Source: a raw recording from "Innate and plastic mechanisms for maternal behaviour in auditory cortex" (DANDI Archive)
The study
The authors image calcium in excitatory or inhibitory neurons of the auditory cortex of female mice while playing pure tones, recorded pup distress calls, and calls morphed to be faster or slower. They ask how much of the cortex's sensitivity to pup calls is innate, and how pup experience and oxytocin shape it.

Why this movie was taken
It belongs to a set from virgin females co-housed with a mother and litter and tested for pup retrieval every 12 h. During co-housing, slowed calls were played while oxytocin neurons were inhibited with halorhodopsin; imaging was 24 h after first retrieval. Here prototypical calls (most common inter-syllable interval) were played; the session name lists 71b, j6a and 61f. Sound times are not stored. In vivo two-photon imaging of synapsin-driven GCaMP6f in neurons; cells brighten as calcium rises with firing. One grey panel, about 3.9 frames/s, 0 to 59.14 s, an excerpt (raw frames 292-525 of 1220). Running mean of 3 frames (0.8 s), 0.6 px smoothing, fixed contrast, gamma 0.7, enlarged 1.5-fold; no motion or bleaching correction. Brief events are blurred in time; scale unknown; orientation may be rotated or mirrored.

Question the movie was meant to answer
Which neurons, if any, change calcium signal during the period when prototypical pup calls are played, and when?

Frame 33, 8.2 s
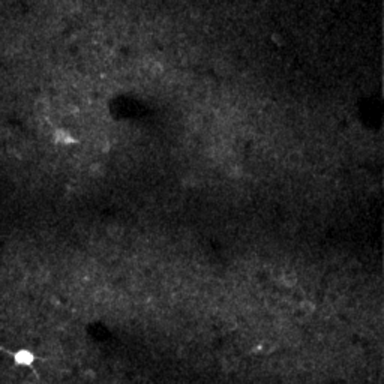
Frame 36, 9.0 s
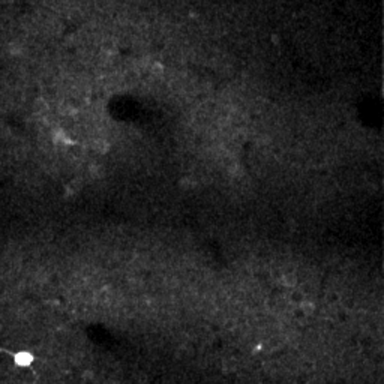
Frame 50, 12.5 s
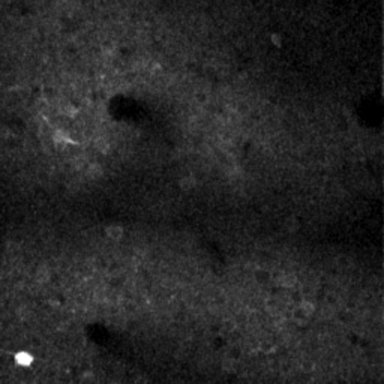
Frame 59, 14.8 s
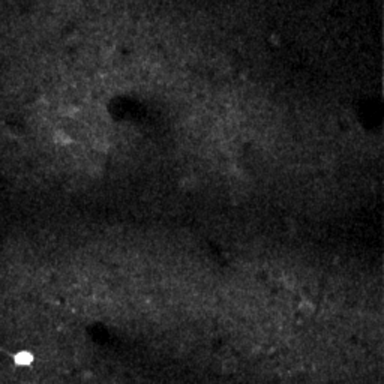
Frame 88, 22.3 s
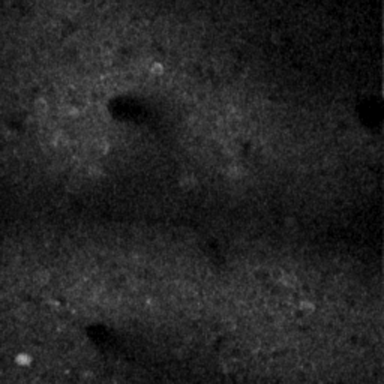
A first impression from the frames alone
Different elements recur about 30 s apart within a 10 s series, as if three calls were cycled. Events near 8.5, 18.5, 28.5, 38.7, 49 and 59 s fall about 10 s apart. Within them, the soma at the edge of the shadowed band is clearest after the 1st and 4th events (about 9 and 39.4-40.2 s). The larger ring neuron is clear at the 5th (48.9 s), and a fainter ring-like patch shows at nearly the same place at 18.4 s (2nd). Both of these events raised neuropil mainly on the far side of the thick-dendrite neuron. The lower spot flares at the 1st, 3rd, 4th and 6th events and skips the 2nd and 5th. The session name lists three calls, so a fixed cycle of three calls every 10 s or so could produce this, with call-selective elements. This is inference: there are only two cycles, the pattern was picked after viewing, and the 13 and 25.5 s events and the spot's 25.6 s flare do not fit. Calls may also have been randomised.

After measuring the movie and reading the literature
Sparse cortical activity on a ten-second grid
In one mouse's auditory cortex, activity in small sets of cells and processes rose in 5 of 5 fully recorded ten-second slots, perhaps following timed sounds, but the idea that three calls took turns every 30 seconds failed when all 48 active spots were counted.

The decisive tests, alignment to a stimulus log and the other frames of the recording, could not be run. The testable 30 s claim came out negative.

The first reader saw activity every 10 s and thought that elements recurred every 30 s, as if three calls were cycled. Counting all 48 active elements, co-activity three slots apart was 9 against 8.0 expected (p 0.32), and 6 against 6.6 without the chosen ones (p 0.76). Whole-image similarity ranked the cyclic pairing first of 15, but second to sixth once the chosen elements were removed. It did not repeat in 2 of 2 other recordings of this mouse. The neuropil asymmetry given for events 2 and 5 is also present at 4 and 6. A few elements do recur: edge soma at 9.0 and 39.2 s, large ring at 18.2 and 48.9 s, and a thin process in slots 1 and 4. Call selectivity is possible but untested.

The 10 s rhythm stands better. Event onsets rose just after the slot mark in 5 of 5 testable slots, and exactly 40 raw frames, 10.24 s, was the best period (0/400 shuffles; scan p 0.007). Against it, only 3 of 5 strong bursts were on the grid, no better than 6 of 40 shifted grids, and the bursts near 12.8 and 25.5 s were as large. A Rayleigh test did not single out 40 frames.

The phase taken from this clip was enriched in both other recordings from the same mouse (joint p 0.0003), with 3 of 5 and 4 of 5 slots rising, though one slot dominated each. Three recordings from other mice showed no significant grid (p 0.31; 0 of 13 strong bursts), with one capped measure in 229 going the other way.

File lengths of 1220 and 2020 frames equal 20 plus 30 or 50 blocks of 40 (my inference). Timed playback therefore seems likelier than chance bursts, about 65% to 30%, in this mouse only. A running mean of three frames cannot make a 40-frame period, but an excerpt with five full slots can easily create an apparent 30 s pattern.

The nearest paper opened, PMC12685297, already reports that repeats of a sound recruit different sparse ensembles in auditory cortex. PMC11538960 used random syllable order. PMC5830453 found low selectivity between pup calls in tagged neurons. The source paper could not be opened. What is left is a probable trial clock in one mouse, which would be useful for archived recordings without sound times if confirmed.

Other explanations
1. Fixed cycle of three calls with call-selective elements, about 12%. Test needed: call order, not available. For: edge soma in slots 1 and 4; ring in 2 and 5; a thin process at (287,64)-(296,74) not named by the reader in 1 and 4 (z 8.8, 10.2); pairing rank 1 of 15. Against: p floor 0.067 with 15 pairings; result depends on chosen elements; ROI counts 9 against 8.0; spot in 1, 3, 4 and 6; other elements in 2-3, 1-3-4 and 1-2-3.
2. Call-selective elements, calls in random order, about 25%. Consistent with the data, not distinguishable without the log.
3. Unreliable responses to any call, about 30%. Predicts mostly different elements per slot and no preferred lag, as the ROI counts show.
(1-3 divide the sound-locked reading, about 65%.)
4. Spontaneous or arousal-linked bursts that fall near a 10 s spacing by chance, about 30%. For: bursts at 12.8 and 25.5 s are off-grid; strong-burst test not significant (6 of 40 shifts); no grid in other mice. Against: 0/400 shuffles, same-mouse phase repeat.
5. Motion, focus, splice or averaging artefact, about 3%. Events are discrete somata and processes; movement per frame is 0.23 px on-grid against 0.19 off in main, 0.49 against 0.39 in 236 and 0.26 against 0.28 in 237. A slightly higher on-grid motion in two of three leaves room for sound- or arousal-linked movement.

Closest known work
NEAREST OPENED: PMC12685297 (passages): repeats of one sound recruit different sparse ensembles in mouse auditory cortex. Same: two-photon imaging, sparse sets differing by trial. Differs: tones and holographic stimulation, awake mice, no pup calls. Left as new here: only a probable trial clock read from recordings without stimulus times, in one mouse.
PMC11538960 (opened): two-photon responses to USV syllables, 10 repeats in random order at 5 s, responsiveness test after Schiavo 2020; cells mostly selective for one stimulus. Same: modality and design. Differs: young mice, adult male calls, known timing.
PMC5830453 (opened): call-tagged neurons in mothers respond to all pup USVs with low selectivity. Differs: electrophysiology.
PMC8387235 (opened, passages): auditory cortex pup-call responses grow with co-housing, then decrease 24 h after retrieval onset in photometry. Differs: no single-cell two-photon, no trial-order result in the passages read.
PMC13321355 (opened, passages): brain-wide pup-call responses. Differs in measurement.
PMC3403242 (opened): discrimination of calls from spike trains in virgins and mothers. Differs: electrophysiology.
PMC8645005 (search result only): distinct neuron populations for calls in marmoset A1.

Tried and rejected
Global brightness periodogram: 40 frames is best in main (power 0.22) and 229, 41 in 236, but 46 in 237, 60 in 213 and 34 in 219; broad peaks. Active-pixel periodogram: best 24 in main, not 40. Rayleigh test on event onsets: 40 ranks only 4 of 41 in main, 35 in 236 and 36 in 237; it suits sharp bursts poorly, so log counts and fixed-phase tests were used. Brightness phase agrees across all six movies at p 0.024, but 213 and 219 sit elsewhere (20.6, 26.8), so not used as support outside the one mouse. Strong-burst test: 3 of 5 on grid, not significant. Whole-image pairing: positive, then shown to depend on chosen elements. Offset control: lag-3 excess in main is highest on-grid (0.096), but 236 has larger off-grid excess (0.18), so lag 3 alone is not trusted. Phase ranks among 40 use overlapping windows and are not independent p values. The window was chosen from the main movie, so only the other movies test it.

